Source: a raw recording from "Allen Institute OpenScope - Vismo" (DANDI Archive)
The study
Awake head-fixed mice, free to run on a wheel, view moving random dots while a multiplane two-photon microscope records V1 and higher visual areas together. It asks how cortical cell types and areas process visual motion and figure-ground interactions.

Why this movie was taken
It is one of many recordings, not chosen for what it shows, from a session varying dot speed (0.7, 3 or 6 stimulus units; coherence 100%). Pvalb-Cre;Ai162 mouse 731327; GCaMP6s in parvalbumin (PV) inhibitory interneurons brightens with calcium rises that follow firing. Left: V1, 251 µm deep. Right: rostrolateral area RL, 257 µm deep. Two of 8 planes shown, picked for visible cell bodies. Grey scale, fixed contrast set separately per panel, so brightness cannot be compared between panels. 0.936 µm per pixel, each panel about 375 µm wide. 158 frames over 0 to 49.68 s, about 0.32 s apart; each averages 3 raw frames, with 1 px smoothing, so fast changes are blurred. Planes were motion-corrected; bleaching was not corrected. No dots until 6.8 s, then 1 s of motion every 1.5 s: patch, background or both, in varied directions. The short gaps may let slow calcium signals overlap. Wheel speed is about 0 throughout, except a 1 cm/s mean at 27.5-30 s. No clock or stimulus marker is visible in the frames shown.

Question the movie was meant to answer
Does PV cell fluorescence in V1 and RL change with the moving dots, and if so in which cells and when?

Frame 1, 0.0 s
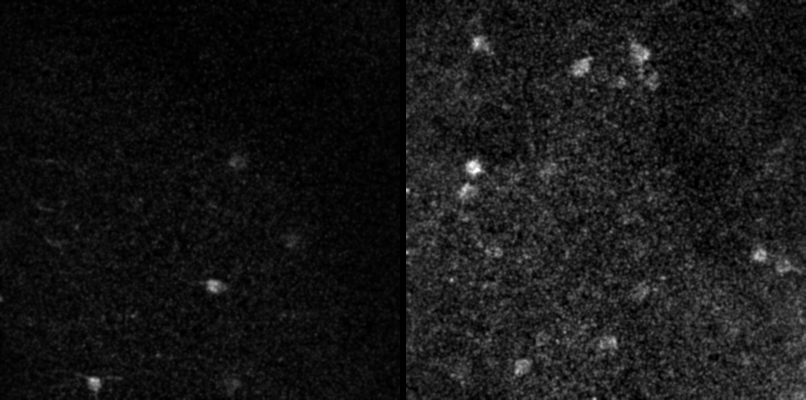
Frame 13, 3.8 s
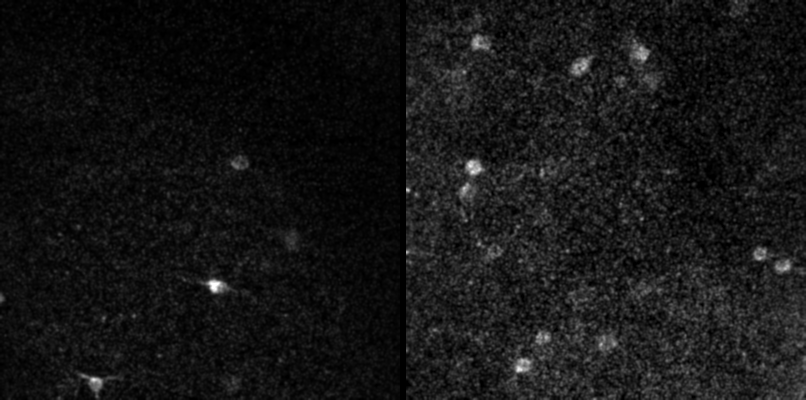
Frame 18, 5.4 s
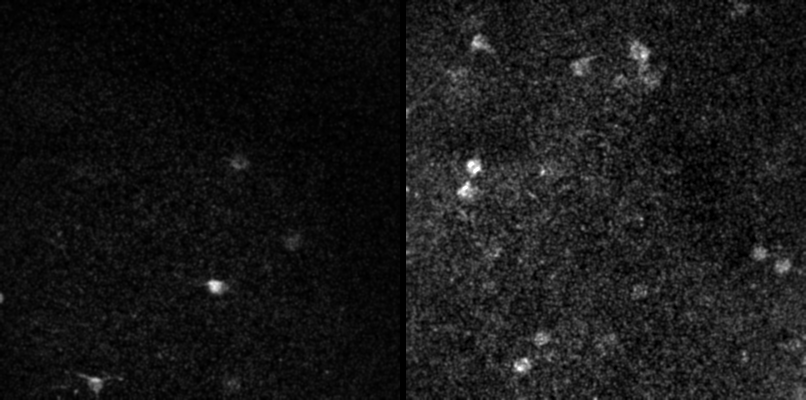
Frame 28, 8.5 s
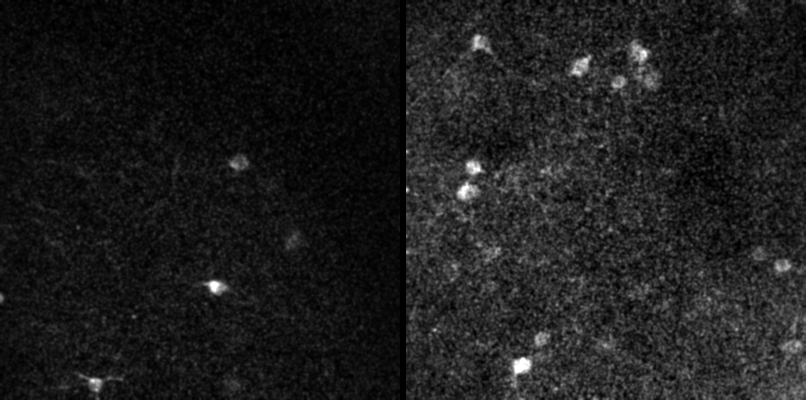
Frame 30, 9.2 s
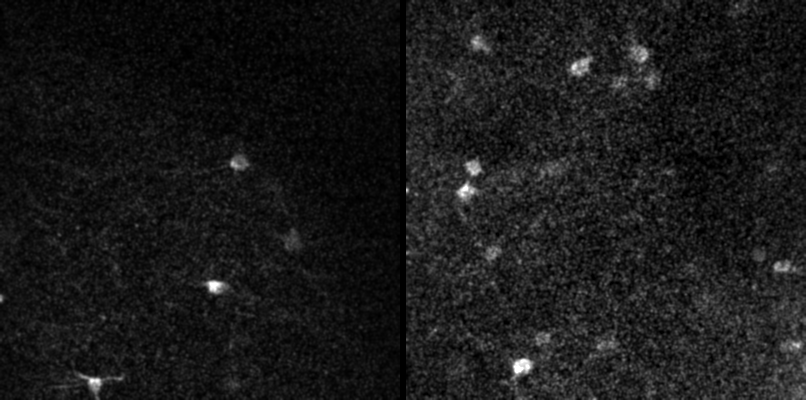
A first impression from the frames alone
PV cells in V1 and RL switch slowly between two opposed sets, as if one hidden variable ran through both areas. The notes treat the shared RL gains and the odd V1 cells separately, but on the contact sheets they look like one slow alternation. Near 7-9, 21-23 and 38-40 s, and partly at 48.7-49.7 s, RL shows its lower bright soma (except at the end), lower left-pair soma, small ring cells and thicker haze. Near most of these times the V1 central soma is strong, and around 5-8 and 37-39 s the V1 bottom and faint right-hand cells are weak. Near 12-16, 24-32 and 43-47 s the RL right-hand soma of the lower group and the V1 bottom cell stand out, while much of the first set fades. The timescale is about ten times slower than the dot bouts. A small axial brain movement shared by both areas is the leading inference. An infraslow arousal or network state that recruits different PV cells would be the biological alternative. Either way, it could unify most of the unexplained RL changes.

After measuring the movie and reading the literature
RL inhibitory cells brighten together; V1 switch unproven
A handful of inhibitory neurons in mouse visual area RL brightened together in three slow bouts within 50 s, but the recording does not show that one hidden variable switches opposed cell groups in RL and V1, and neither the moving dots nor the animal's state is established as the cause.

What is seen: in RL, 5 of 16 PV cells measured, plus the haze, are brighter in all three bouts named by the first reader (7-9, 21-23 and 38-40 s) than in the lulls that follow. One RL cell and six of seven V1 cells are dimmer then; the V1 central cell is brighter.

What is not shown is one hidden variable. The leading slow components of V1 and RL correlate at -0.51, which random slow signals match or exceed 38% of the time; automatically picked cells give -0.21 and neuropil -0.07, although the same method detects sharing in other movies. RL has one co-active group and only one clearly opposed cell, and the V1 central cell does not belong to V1's main component. Some narrower cross-area correlations reach uncorrected p of 0.006-0.05, but the component involved changes with the window. In the only other movie of the same cells, the supposed opponents rise together during running.

The tests that would decide the cause, a z-stack or adjacent planes for axial motion and pupil or face video for arousal, could not be run. Indirect evidence is mostly against axial movement: soma sizes stay the same, touching cells diverge, and the V1 central soma changes with its dendrites. Fine structure does differ slightly between states, so a small shift remains possible.

The stimulus, which the reader did not consider, is a serious candidate for RL. All four trials with the patch moving at 180 degrees at 3 or 6 units are followed by a rise, against 8 of 25 other trials. The fit is r=0.80, with corrected p from below 0.001 to 0.034 depending on the null, weakening to 0.069 by circular shift without the first bout. But two of three bouts began before their matching trial, the fifth cell alone shows no significant tuning, and such trials did not drive these cells in the other movie. I give stimulus as main driver 45% and spontaneous or arousal-related activity 40%. V1's lull at 37-39 s plausibly reflects two patch-only trials in a row; V1's preference for background is clear in the re-imaged field but weak here.

Averaging three frames cannot make bouts of several seconds, but a short excerpt of two chosen planes, 1.5 s trial spacing and slow GCaMP6s can make few events look like an alternation. Opposed infraslow coupling linked to pupil is known (PMC6458908). What remains new is small: a few RL PV cells co-varying slowly in one clip.

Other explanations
(a) Infraslow arousal or network state, or spontaneous RL group activity, as main driver (about 40%; some contribution is likely). For: 2 of 3 bouts start before the matching trial; RL set vs V1 central still r=0.51 and RL right lower soma vs V1 r=0.46 after stimulus regression. Against one shared opposed variable: PC1-PC1 not significant; with running both sets rise. Needed test, pupil or face data: cannot be run.
(b) Axial brain movement (about 5%). Needed test, z-stack or adjacent planes: cannot be run. Against: rms radius differs by at most 0.17 px in 22 somata; soma shape r 0.91-0.996 in 21 of 22 (faint V1 mid cell 0.88); touching RL left-pair cells diverge; the V1 central soma gains with its dendrites while neighbours lose. Going the other way: fine structure between cells is slightly less similar between than within states (V1 0.755 vs 0.777/0.772; RL 0.658 vs 0.724/0.683; about 0.5 vs the other session), the B epochs resemble the other session a little more (V1 0.52-0.57 vs 0.50-0.53, RL 0.49-0.51 vs 0.47), mean residual y offset between states is 0.5 px in V1 and 0.35 px in RL, and centroids move up to about 0.65 px (RL right lower soma). Active axons could do this; a small z change is not excluded.
(c) Chance alignment of slow traces with three cycles (about 10% for the RL-stimulus link; cannot be rejected for the V1-RL opposition).
(d) Making of the movie: 3-frame averaging and 1 px smoothing cannot create bouts lasting several seconds; fixed contrast and little saturation exclude display; non-monotonic traces exclude bleaching. Choosing 2 of 8 planes, one 50 s excerpt and smoothing before correlation can all make few slow cycles look organised.
(e) Neuropil contamination: traces are annulus-subtracted and soma changes of about 1.6- to 3.6-fold far exceed the 4% haze change.

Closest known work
Nearest: PMC6458908 (Okun 2019; passages opened). Infraslow, not fast, coupling of single neurons to the population is bimodal, about 30% near antiphase, and linked to pupil; cites similar V1 results. Same: slow opposed single cells. Differs: spikes, long recordings, pupil measured, not PV-specific, no paired V1-RL imaging. Left as new: only that a few RL PV cells co-vary slowly in one clip.
PMC5030095 (Pakan 2016; passages opened): locomotion raises V1 PV activity during visual stimulation, with diverse context dependence. Same: V1 PV calcium and state. Differs: locomotion, V1 only.
PMC7366664 (coherent dot motion in mouse visual areas; passages opened): same dots and areas; the passages read do not report PV cells or slow bouts.
PMC8853659 (pupil and human MEG; passages opened): arousal effects differ by area and frequency; not single cells.
PMC6557841 (subtype-specific coupling in V1; abstract only). PMC7318612 (z-motion correction; abstract only).

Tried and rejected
Cross-area PCA with phase-randomised surrogates, manual and automatic ROIs: leading components not significantly coupled in this movie. The same test does find shared same-sign signals elsewhere: V1-RL neuropil r=0.74 in the running movie; V1-AL neuropil r=0.45 (p=0.056), 0.79, 0.69, 0.87; PC1-PC1 significant and positive in 2 of 5 other movies. So the method can detect sharing.
Lateral shift, soma shape and fine structure for axial movement: no evidence that it explains the sets, small differences listed under rivals.
Fixed opposed sets in the re-imaged field: not found.
P180 drive of the RL set there: not found.
Stimulus drive of RL right lower soma: not found (p=0.67). Of V1 right/mid/left-edge mean: not significant (p=0.14).
My first draft put the stimulus account at 60%; a per-trial check showed the second bout also began early, so it was lowered.

